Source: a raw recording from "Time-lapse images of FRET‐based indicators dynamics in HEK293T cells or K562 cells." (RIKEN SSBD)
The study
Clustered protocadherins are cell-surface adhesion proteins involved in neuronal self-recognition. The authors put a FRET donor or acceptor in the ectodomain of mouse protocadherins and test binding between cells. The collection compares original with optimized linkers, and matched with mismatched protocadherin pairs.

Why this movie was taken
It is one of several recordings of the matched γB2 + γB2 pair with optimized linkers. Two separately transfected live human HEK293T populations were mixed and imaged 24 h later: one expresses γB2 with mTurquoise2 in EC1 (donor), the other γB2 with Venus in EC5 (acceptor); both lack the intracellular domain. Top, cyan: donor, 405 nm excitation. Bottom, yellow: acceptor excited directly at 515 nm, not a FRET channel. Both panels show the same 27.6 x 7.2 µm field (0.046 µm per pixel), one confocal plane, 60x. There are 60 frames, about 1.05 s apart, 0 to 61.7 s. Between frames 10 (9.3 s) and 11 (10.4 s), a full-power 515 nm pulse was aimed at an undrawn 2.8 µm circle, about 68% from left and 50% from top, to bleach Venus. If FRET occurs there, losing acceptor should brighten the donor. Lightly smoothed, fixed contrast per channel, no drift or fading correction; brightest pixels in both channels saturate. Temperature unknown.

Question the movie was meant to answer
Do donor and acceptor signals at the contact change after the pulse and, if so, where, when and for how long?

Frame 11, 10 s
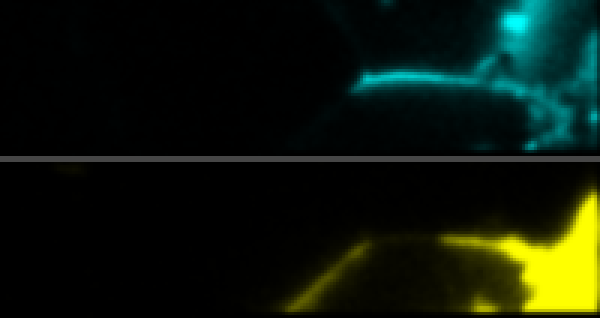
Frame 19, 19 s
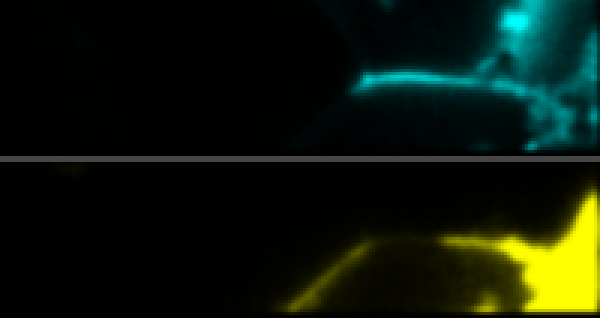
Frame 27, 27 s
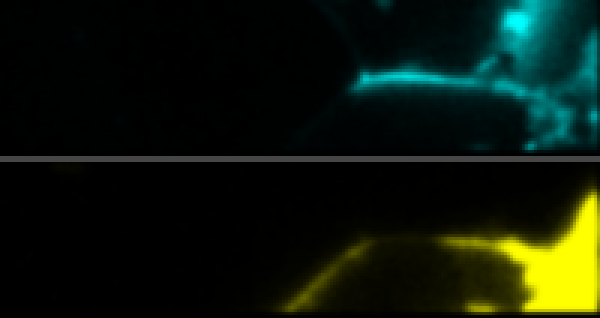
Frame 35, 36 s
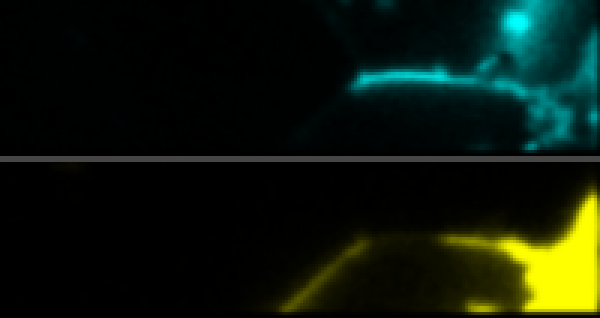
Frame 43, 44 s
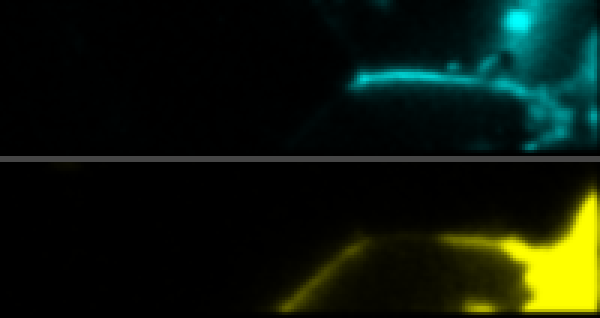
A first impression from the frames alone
Acceptor γB2 is almost immobile at the contact although it has no intracellular domain. The frames show Venus-γB2 lost from about 3 µm of contact in one frame. For the next 51 s the gap stays put, its fold-side end hardly softens, and mTurquoise2 stays bright. A freely diffusing membrane protein would be expected to blur that end within seconds. Cytoplasmic-tail anchoring is unlikely because the tail is absent. I infer that trans pairing, probably with cis assembly, makes a near-static ectodomain lattice. The donor gain gives a second readout, since exchange with fresh acceptors should restore quenching and this is not seen.

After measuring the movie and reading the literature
Bleached adhesion protein barely moves, matched or not
After part of a cell-cell contact was bleached, a tailless adhesion protein stayed nearly in place for 50 seconds in all six movies, including two with a mismatched partner, so matched pairing is not needed for most of the stillness, although it may add a little.

The question is whether tailless γB2 protocadherin is held still in a cell-cell contact, and by what. The decisive tests, free-membrane bleaching and cis- or trans-dead mutants, are not in the files opened, so the mechanism stays untested.

What is seen. The pulse removed about 90% of Venus-γB2 from 3.7 µm of contact. The core stayed at 0.10 of unbleached membrane, where a fully mobile protein at D = 0.05 µm²/s would have regained 0.28. The fold-side edge barely softened, sigma 0.40 to 0.48 µm. Fits with free fading gave D of 0.0004-0.001 µm²/s and at most about a tenth mobile; the same fit recovered simulated mobile pools of 10% and more. Smoothing and enlargement could blur an edge but not freeze it. The gap persists in 6 of 6 movies. For scale, LI-cadherin in HEK293 contacts moves at 0.124 µm²/s.

What fails, at least in part, is the cause. The mismatched pair, γB2 acceptor facing a γB2γA3 donor, shows no FRET in the paper and no donor gain here (1.03, 1.04). In 2 of 2 such contacts the acceptor gap was deep and fixed, with D overlapping the matched values. Matched trans pairing is thus not needed for most of the stillness.

Measurements against my reading: in both mismatched movies the fade-corrected core rises more than in the four matched ones (by about 0.10-0.11 against -0.01 to +0.03). With local background this survives in one, at 0.04-0.06, equal to a mobile pool of roughly a quarter at D = 0.05; in the other it ranges from -0.10 to +0.08 with the background chosen. Trans pairing may therefore hold a minority, and two contacts cannot settle it.

The donor argument is weak. Main-movie donor stays near 1.5x, but unbleached contact donor rises to 1.23x, and in the other 3 matched movies gap donor declines without acceptor return. Donor persistence only restates that acceptors did not come back.

What remains is inference: cis assembly or crowding, a generally slow membrane, an unknown stage temperature, or photodamage. Two probable free-membrane edges were also slow, but dim, moving or beaded.

Literature. The source bleaches for FRET only; the Fig. 2d caption implies a plotted Venus trace, unseen. The nearest opened paper shows tailless γB4 in an ordered zigzag at HEK293 contacts; tailless E-cadherin is mostly mobile. Ten searches found no FRAP of a clustered protocadherin, which is weak evidence of absence. New here are only the mobility estimate and its persistence opposite a mismatched partner.

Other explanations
1. Matched trans pairing plus cis assembly makes the lattice (first reader). For: ordered zigzag of γB4 without intracellular domain between HEK293 cells (PMC11830823); core rise larger in mismatched movies. Against: most mismatched protein is as static (2 of 2). As main cause 20%; as minor contributor about 40%.
2. Cis assembly or crowding without matching. For: static in 2 of 2 mismatched contacts. Untested: no cis mutant. 35%.
3. Generally slow membrane, cool stage, cortical corrals or cleft. For: temperature unknown; free-arm edges in 2 of 2 movies that have one are slow or static (other2 D 0.0016-0.0020; other5 0), but those arms are dim, moving or beaded. Against: movement of vesicles and a donor bud shows living cells (prompt frames); LI-cadherin in HEK293 contacts has D 0.124 µm²/s. 30%.
4. Imaging fading hides recovery. Against: fading of 25-35% is fitted per frame, and a simulated 10% mobile pool was recovered. Under 5%.
5. Local photodamage or crosslinking by the pulse. Not excluded. 10%.
6. Processing artefact. The 0.8-pixel Gaussian and 3x enlargement can only soften edges, not freeze them; single frames are used, fixed contrast is linear, and windows avoid saturation. Under 3%.

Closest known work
Nearest: PMC11830823 (opened by passages). Same: a γB protocadherin without intracellular domain at HEK293 contacts, forming an ordered array. Differs: γB4, static electron tomography; keyword search found no FRAP or mobility data. What is left as new: a mobility estimate for tailless γB2, and its persistence opposite a mismatched partner.
PMC8593154 (opened): source; same constructs and pulse, used for FRET efficiency, no mobility analysis.
PMC3478510 (opened by passages): LI-cadherin FRAP in HEK293 contacts, D 0.124 µm²/s, full redistribution in minutes; opposite result. It cites E-cadherin as largely immobile in mature plaques or at 0.0007 µm²/s.
PMC4728362 (opened by passages): loss of the tail lowers E-cadherin's immobile fraction from about 60% to about 30%; tailless protein there is mostly mobile.
PMC4660814 (opened by keyword): Pcdh cytoplasmic association; no FRAP passages found.
PMC3847041 (abstract only): N-cadherin cis and trans mutants by time-lapse and FRET.

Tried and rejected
Donor gain as a second readout: rejected. In the 3 other matched movies gap donor falls with no acceptor return (1.28 to 1.05, 1.22 to 1.04, 1.20 to 0.74, the last with donor signal rearranging), while mismatched gap donor fades 19-27% over the movie from imaging. Gap donor brightness depends on acceptor return, so it cannot report donor exchange.
Interior signal as a mobile-pool control: not used; it stays low near the pulse in 4 of 4 tested but is dim and mixed with out-of-focus membrane, and in other7 it rises from 0.22 to 0.40 corrected, which is one way the band floor there could rise.
Main left edge as free membrane: rejected; donor-positive contact starts at s = 83, gap half-maximum at s = 93.
Flank-only signal rises in all six movies after fading correction (+0.025 to +0.323), so core values without local background overstate recovery, while subtracting the brighter flank drives other7 negative. No background choice is clean there.
Duplicated frames, saturation and drift in the main movie: rejected. other2 and other3 drift about 3 px (0.14 µm).

